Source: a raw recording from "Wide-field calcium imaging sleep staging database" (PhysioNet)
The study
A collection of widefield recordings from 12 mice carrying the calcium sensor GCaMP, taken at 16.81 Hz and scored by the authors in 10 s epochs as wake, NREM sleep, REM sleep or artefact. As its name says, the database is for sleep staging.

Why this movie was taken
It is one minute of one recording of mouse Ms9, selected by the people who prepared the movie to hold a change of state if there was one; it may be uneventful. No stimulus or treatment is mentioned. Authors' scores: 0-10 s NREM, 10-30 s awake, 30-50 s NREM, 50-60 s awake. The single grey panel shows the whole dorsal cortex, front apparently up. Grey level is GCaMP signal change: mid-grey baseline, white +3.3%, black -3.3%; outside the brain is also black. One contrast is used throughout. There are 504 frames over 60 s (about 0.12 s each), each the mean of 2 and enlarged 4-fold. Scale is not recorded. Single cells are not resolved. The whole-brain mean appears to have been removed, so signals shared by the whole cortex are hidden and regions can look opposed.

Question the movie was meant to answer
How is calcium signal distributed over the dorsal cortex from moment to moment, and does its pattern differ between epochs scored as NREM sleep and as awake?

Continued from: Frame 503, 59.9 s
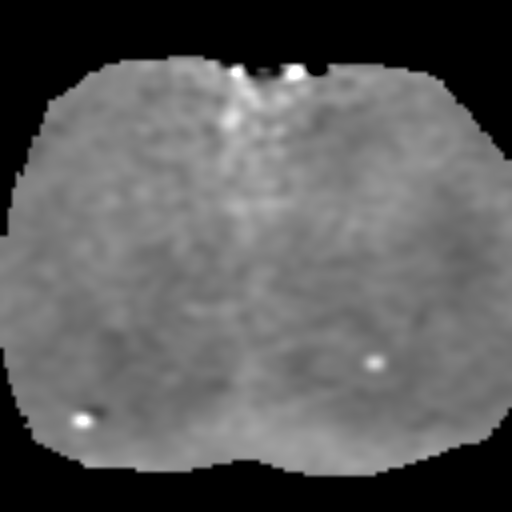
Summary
Cortical areas are tied together by thalamic input, local recurrent circuits and callosal fibres, so left and right partners often gain or lose activity together. GCaMP reports this as calcium summed over many neurons, here relative to the cortical average and mostly changing by under 1%. In scored NREM (0-10 s), weak frontal, central, lateral and midline patterns replaced one another within a second or two, including a clear frontolateral dip opposite a central-parietal rise at 6.7 s. In scored wakefulness (10-30 s), this turnover continued: central sensorimotor cortex rose on both sides near 10, 14, 21 and 29 s, the last together with frontal cortex above a low parietal belt. In the second NREM bout, central cortex fell below average, from about 34 s in one hemisphere and intermittently in the other, and deeply on both sides at 43.2-44.3 s, while posterior areas stayed raised. Reduced motor and sensory drive or repeated unresolved down states could explain this. After partial recovery near 50.5 s, a bilateral trough at 50.7-52.7 s, already scored awake, moved from front to back and gave way to shallow, midline-biased patterns.

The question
Partly. Calcium signal is distributed as changing, roughly bilateral regional patterns rather than fixed active areas. Most do not separate the states: a frontolateral dip with a raised posterior midline appears at 7.9 s in NREM and at 11.0 s in wakefulness, central rises occur in both, and second-scale fluctuations are about as large in both. The clearest difference is the long central deficit in the second NREM bout (seen at 38.6 and 46.3 s), compared with the weaker patterns of wakefulness at 23.1 and 59.9 s. However, the first NREM bout lacks it, and it is present at 51.5 s. In three other minutes from this mouse, a lasting central deficit appeared in part of NREM in two, was also strong in the first 10 s scored REM in one of those, was absent from 30 s of NREM in the third, and did not occur in their scored wakefulness. It therefore seems to favour sleep in this animal without marking it dependably. Mean removal hides global slow waves, and 10 s scores cannot time transitions.

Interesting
First, the central deficit outlasted single down states and was uneven between hemispheres: one stayed low almost continuously for about 19 s, into scored waking, while the other often returned to baseline. Sensorimotor cortex might disengage in some sleep and re-engage unevenly. I am fairly sure of the relative dip, unsure of its cause. Haemoglobin-corrected imaging without mean removal, with EEG and EMG over many bouts, would separate neuronal silence from blood volume, which is known to rise in mouse NREM (PMC7758068).

Second, frontolateral changes were followed about 0.8 s later by similar changes in central cortex (correlation about 0.5), both as peaks (31.5 then 32.4 s) and as troughs (6.8 then 8.5 s; 51.4 then 52.1 s). The same lead, 0.6-0.8 s, appears in three other minutes of this mouse, so it is not a waking sequence. Slow waves travelling from front to back, with their shared part removed, could leave this trace; such waves also occur in resting wakefulness (PMC5401891). Confidence is moderate in the order and low in the cause; recordings that keep the mean, with video of whisking and posture, would test it.

Third, the midline and vessel-like lines stood out dark beside active central cortex and bright beside dim cortex (43.8-45.0 and near 52 s). This suggests the change lies in tissue between vessels, perhaps in neurons. However, the frontal midline also became persistently bright in the last third of the movie and stayed bright after central cortex recovered, so slow vascular change, movement or drift adds to it. Confidence is low; reflectance imaging and a calcium-independent fluorophore would test for blood and movement effects.

